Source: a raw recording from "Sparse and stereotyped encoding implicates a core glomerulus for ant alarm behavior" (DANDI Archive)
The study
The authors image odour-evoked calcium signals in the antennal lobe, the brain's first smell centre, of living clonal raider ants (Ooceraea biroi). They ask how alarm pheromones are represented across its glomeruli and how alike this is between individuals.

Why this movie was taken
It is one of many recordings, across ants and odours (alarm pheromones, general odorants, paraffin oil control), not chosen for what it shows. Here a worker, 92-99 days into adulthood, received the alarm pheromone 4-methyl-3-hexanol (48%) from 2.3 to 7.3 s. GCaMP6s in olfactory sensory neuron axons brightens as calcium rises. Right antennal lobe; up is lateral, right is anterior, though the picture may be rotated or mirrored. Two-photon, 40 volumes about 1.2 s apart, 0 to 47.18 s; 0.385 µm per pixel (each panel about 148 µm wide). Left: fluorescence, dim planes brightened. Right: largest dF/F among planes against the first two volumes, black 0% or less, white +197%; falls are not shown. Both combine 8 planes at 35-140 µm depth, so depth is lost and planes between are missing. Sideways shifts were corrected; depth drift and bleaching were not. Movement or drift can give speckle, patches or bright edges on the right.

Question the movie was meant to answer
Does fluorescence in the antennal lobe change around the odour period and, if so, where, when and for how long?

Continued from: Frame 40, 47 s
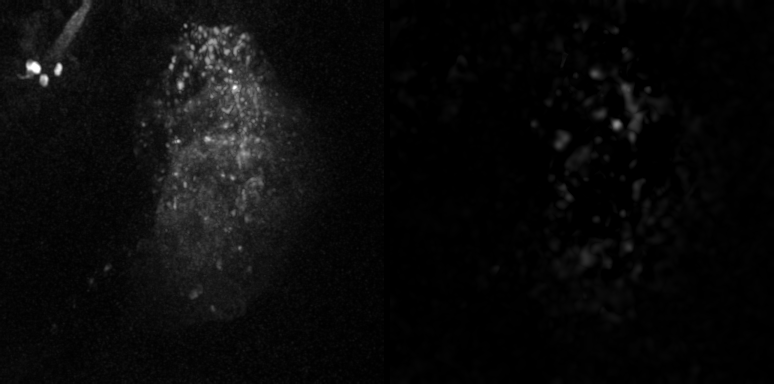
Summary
Olfactory sensory neurons carry odour information from the antenna to glomeruli, where calcium entering their terminals brightens GCaMP6s. Before the pulse the terminals were quiet. From about 1-2 s the brain probably drifted in depth, producing scattered signal without a clear response. From about 6 s, 4-methyl-3-hexanol apparently drove input to a few sites: lateral-anterior, mid-lobe, medial, a weaker arc between the first two, and small central and posterior-medial spots. Signals grew past the valve closing at 7.3 s, most peaking at about 10-13 s and the mid-lobe ring staying near its maximum to about 21 s, probably because odour arrived late and lingered. Most of the sampled lobe stayed dark.

The sites then faded unequally. The lateral-anterior glomerulus eased from about 13 s, was at half its peak by 22 s and kept only a weak patch from 31 s. The arc faded by about 23 s, and the posterior-medial spot largely dissolved by 29 s. The medial signal came and went with tissue position, so its decline is uncertain. The mid-lobe ring declined from about 21 s, to under half its peak by 33 s and a weak hook at 47 s. When the brain returned to nearly the same position at 31 and 40 s, the ring had lost more than half its signal between the two, so calcium really cleared. Repeated displacement distorted the rest of these declines.

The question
Largely answered for where and when, less for how long. Fluorescence changes after odour onset: compact, glomerulus-sized sites emerge by 6-7 s, strengthen to 10-11 s, and stay in place while surrounding speckle comes and goes. The 7, 10 and 11 s frames show this best. First signal comes 2.5-3.7 s after the nominal valve opening, much of it probably delivery delay. Odour input is most convincing in the lateral-anterior, arc, mid-lobe and medial glomeruli, because a second trial of this alcohol in the same ant lights the same four places; it is less certain posterior-medially, where that trial shows little. The response outlasts the pulse, at least to 15-17 s and probably past 30 s in the mid-lobe (21, 31 and 33 s frames). Its end is not measurable, because depth shifts (notably 11, 18, 31, 33 and 40 s) confound it; bleaching of roughly 10-20% is too small to explain the declines. Without a paraffin control these trials cannot prove odour specificity, and unsampled planes may hide other glomeruli. Sparse input agrees with other work on this ant, where only a small fraction of about 500 glomeruli responded to related alarm pheromones [PMC11265976].

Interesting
1. The mid-lobe glomerulus signals as a ring around a darker core, and the medial one sometimes does too (10-21 s). The mid-lobe ring recurs in other trials of this ant, so it is not just an edge drawn by displacement. Sensory terminals may occupy mainly the outer shell, as in honeybees, where sensory axon branches lie mainly in the outer regions of glomeruli [PMC4148592]. I am confident of the ring, fairly confident of the cause. Finely spaced z-stacks with synaptic and projection-neuron labels would test it.

2. Glomeruli differ in timing and perhaps in tuning. Mid-lobe input outlasts the lateral-anterior, as it also does in the second trial. In a trial of the ketone 4-methyl-3-heptanone in the same ant, the mid-lobe ring and the arc respond clearly but the lateral-anterior and medial sites little or not at all, so those two may prefer the alcohol. Alcohol-selective and broad alarm glomeruli are known in this ant [PMC11265976], but matching these sites to them is a guess. Confidence is moderate. Motion-corrected volumes at several doses, with odour at the antenna measured by photoionisation detector, would separate receptor kinetics from lingering odour.

3. The brain appears to switch repeatedly between similar positions, with the same mid-lobe border returning at 31 and 40 s. Haemolymph pumping or muscle contraction could do this, possibly modulated by alarm. The movement is likely; its cause is a guess. Simultaneous body video during pheromone and paraffin trials would test it.

